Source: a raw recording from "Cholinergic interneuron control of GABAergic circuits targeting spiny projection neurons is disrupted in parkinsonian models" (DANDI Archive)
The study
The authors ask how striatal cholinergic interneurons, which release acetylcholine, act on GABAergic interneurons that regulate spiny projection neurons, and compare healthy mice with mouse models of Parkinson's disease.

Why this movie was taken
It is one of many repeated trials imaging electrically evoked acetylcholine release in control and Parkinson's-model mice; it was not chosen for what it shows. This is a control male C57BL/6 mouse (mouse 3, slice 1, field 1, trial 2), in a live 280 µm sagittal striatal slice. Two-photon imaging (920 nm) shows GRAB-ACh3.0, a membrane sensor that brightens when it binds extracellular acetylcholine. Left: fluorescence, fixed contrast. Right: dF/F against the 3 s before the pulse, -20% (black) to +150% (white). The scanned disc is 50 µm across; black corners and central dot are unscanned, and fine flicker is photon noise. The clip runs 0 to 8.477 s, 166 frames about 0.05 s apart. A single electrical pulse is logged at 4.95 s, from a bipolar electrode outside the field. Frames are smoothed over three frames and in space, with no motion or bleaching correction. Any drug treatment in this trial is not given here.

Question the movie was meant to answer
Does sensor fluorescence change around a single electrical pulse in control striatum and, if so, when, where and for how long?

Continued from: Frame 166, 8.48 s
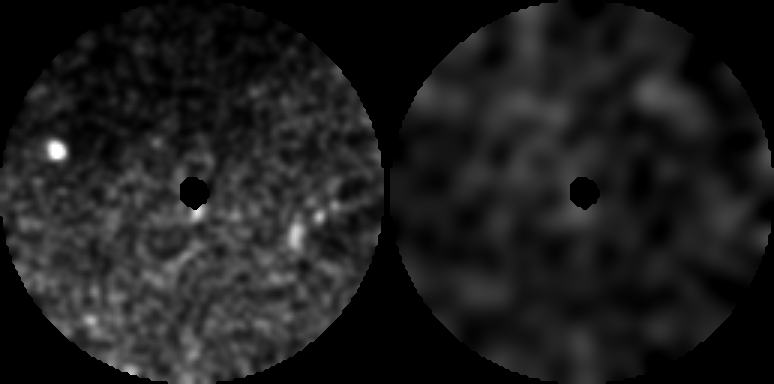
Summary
In striatum, cholinergic interneuron axons branch densely. Other work shows that they release acetylcholine from many sites, and acetylcholinesterase rapidly hydrolyses it. GRAB-ACh3.0 on neuropil membranes reports how much transmitter reaches them.

From 0 to 4.83 s the tissue showed only noise-like patches on a slow dimming of several percent, probably bleaching, so any spontaneous release was too sparse or scattered to resolve. A faint rise at 4.88 s, probably smoothing across the 4.95 s pulse, became clear at 4.93 s. The sensor-rich neuropil peaked near 60-80% dF/F at 4.98-5.03 s. The middle of the disc led its rim by about 50 ms, but three other control slices show the same ring-shaped lag, so this is probably scan order. Many varicosities probably fired at once, whether their axons were excited directly or through other fibres.

Decline began by 5.09 s and followed a roughly 0.2 s time constant. The signal was down to 5-15% at 5.45 s and near baseline by 5.70 s, probably through hydrolysis, diffusion and sensor unbinding. No second release was evident by 8.48 s, and the final level, about 3% low, continues the earlier drift and needs no undershoot.

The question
Yes: control striatum responds to the pulse with one clear, transient rise in sensor fluorescence. The frames without a transient through 4.83 s, the climb at 4.93-5.03 s, the decay at 5.09-5.45 s and the return by 5.70 s show it. The response fills the sensor-rich neuropil unevenly. It is smaller in the sensor-poor zone, where the little fluorescence present rises by about a quarter, and nearly absent in the compact spot and in bright puncta beside the dark pocket. It lasts about 0.5-0.75 s, with a width at half height near 0.25 s.

The movie answers when, where and for how long clearly for this trial. Onset is known only to within about 0.1 s because of smoothing and scan order, and individual release sites are unresolved. Three other control slices also responded, with average peaks of about 25-100% and decays of 0.2-0.3 s, but this trial cannot establish reliability at this site, the mechanism of release, or any difference from Parkinson's-model mice.

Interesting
1. The response was nearly simultaneous but uneven: the pattern of stronger and weaker tissue recurs in frames that share no scans. This could reflect dense, distributed release with local differences in release or sensor gain. I am fairly confident of the pattern, less of the cause. Averaging trials would show whether hotspots recur; tetrodotoxin and glutamate-receptor blockers would test for axonal spikes and for indirect drive.

2. The signal fell by about 22% each frame, with no visible slow tail. In other striatal slices, inhibiting acetylcholinesterase prolonged this sensor's signal without changing its single-pulse peak (PMC13449880), while a model gives diffusion the main role close to release sites (PMC8878708). I am confident of the decay and unsure what limits it here. Partial acetylcholinesterase inhibition in this preparation, and calibration of sensor off-kinetics, would separate these.

3. The weakest response beside the dark pocket lay over bright puncta and the pocket's inner margin, and held through the peak and decay (4.98-5.19 s), whereas the dim pocket itself brightened. The puncta may be autofluorescent granules or sensor inside a cell, perhaps around a soma. Confidence is good for the weak response and low for identity. Spectral imaging for autofluorescence, then staining for neuronal markers, would test this.

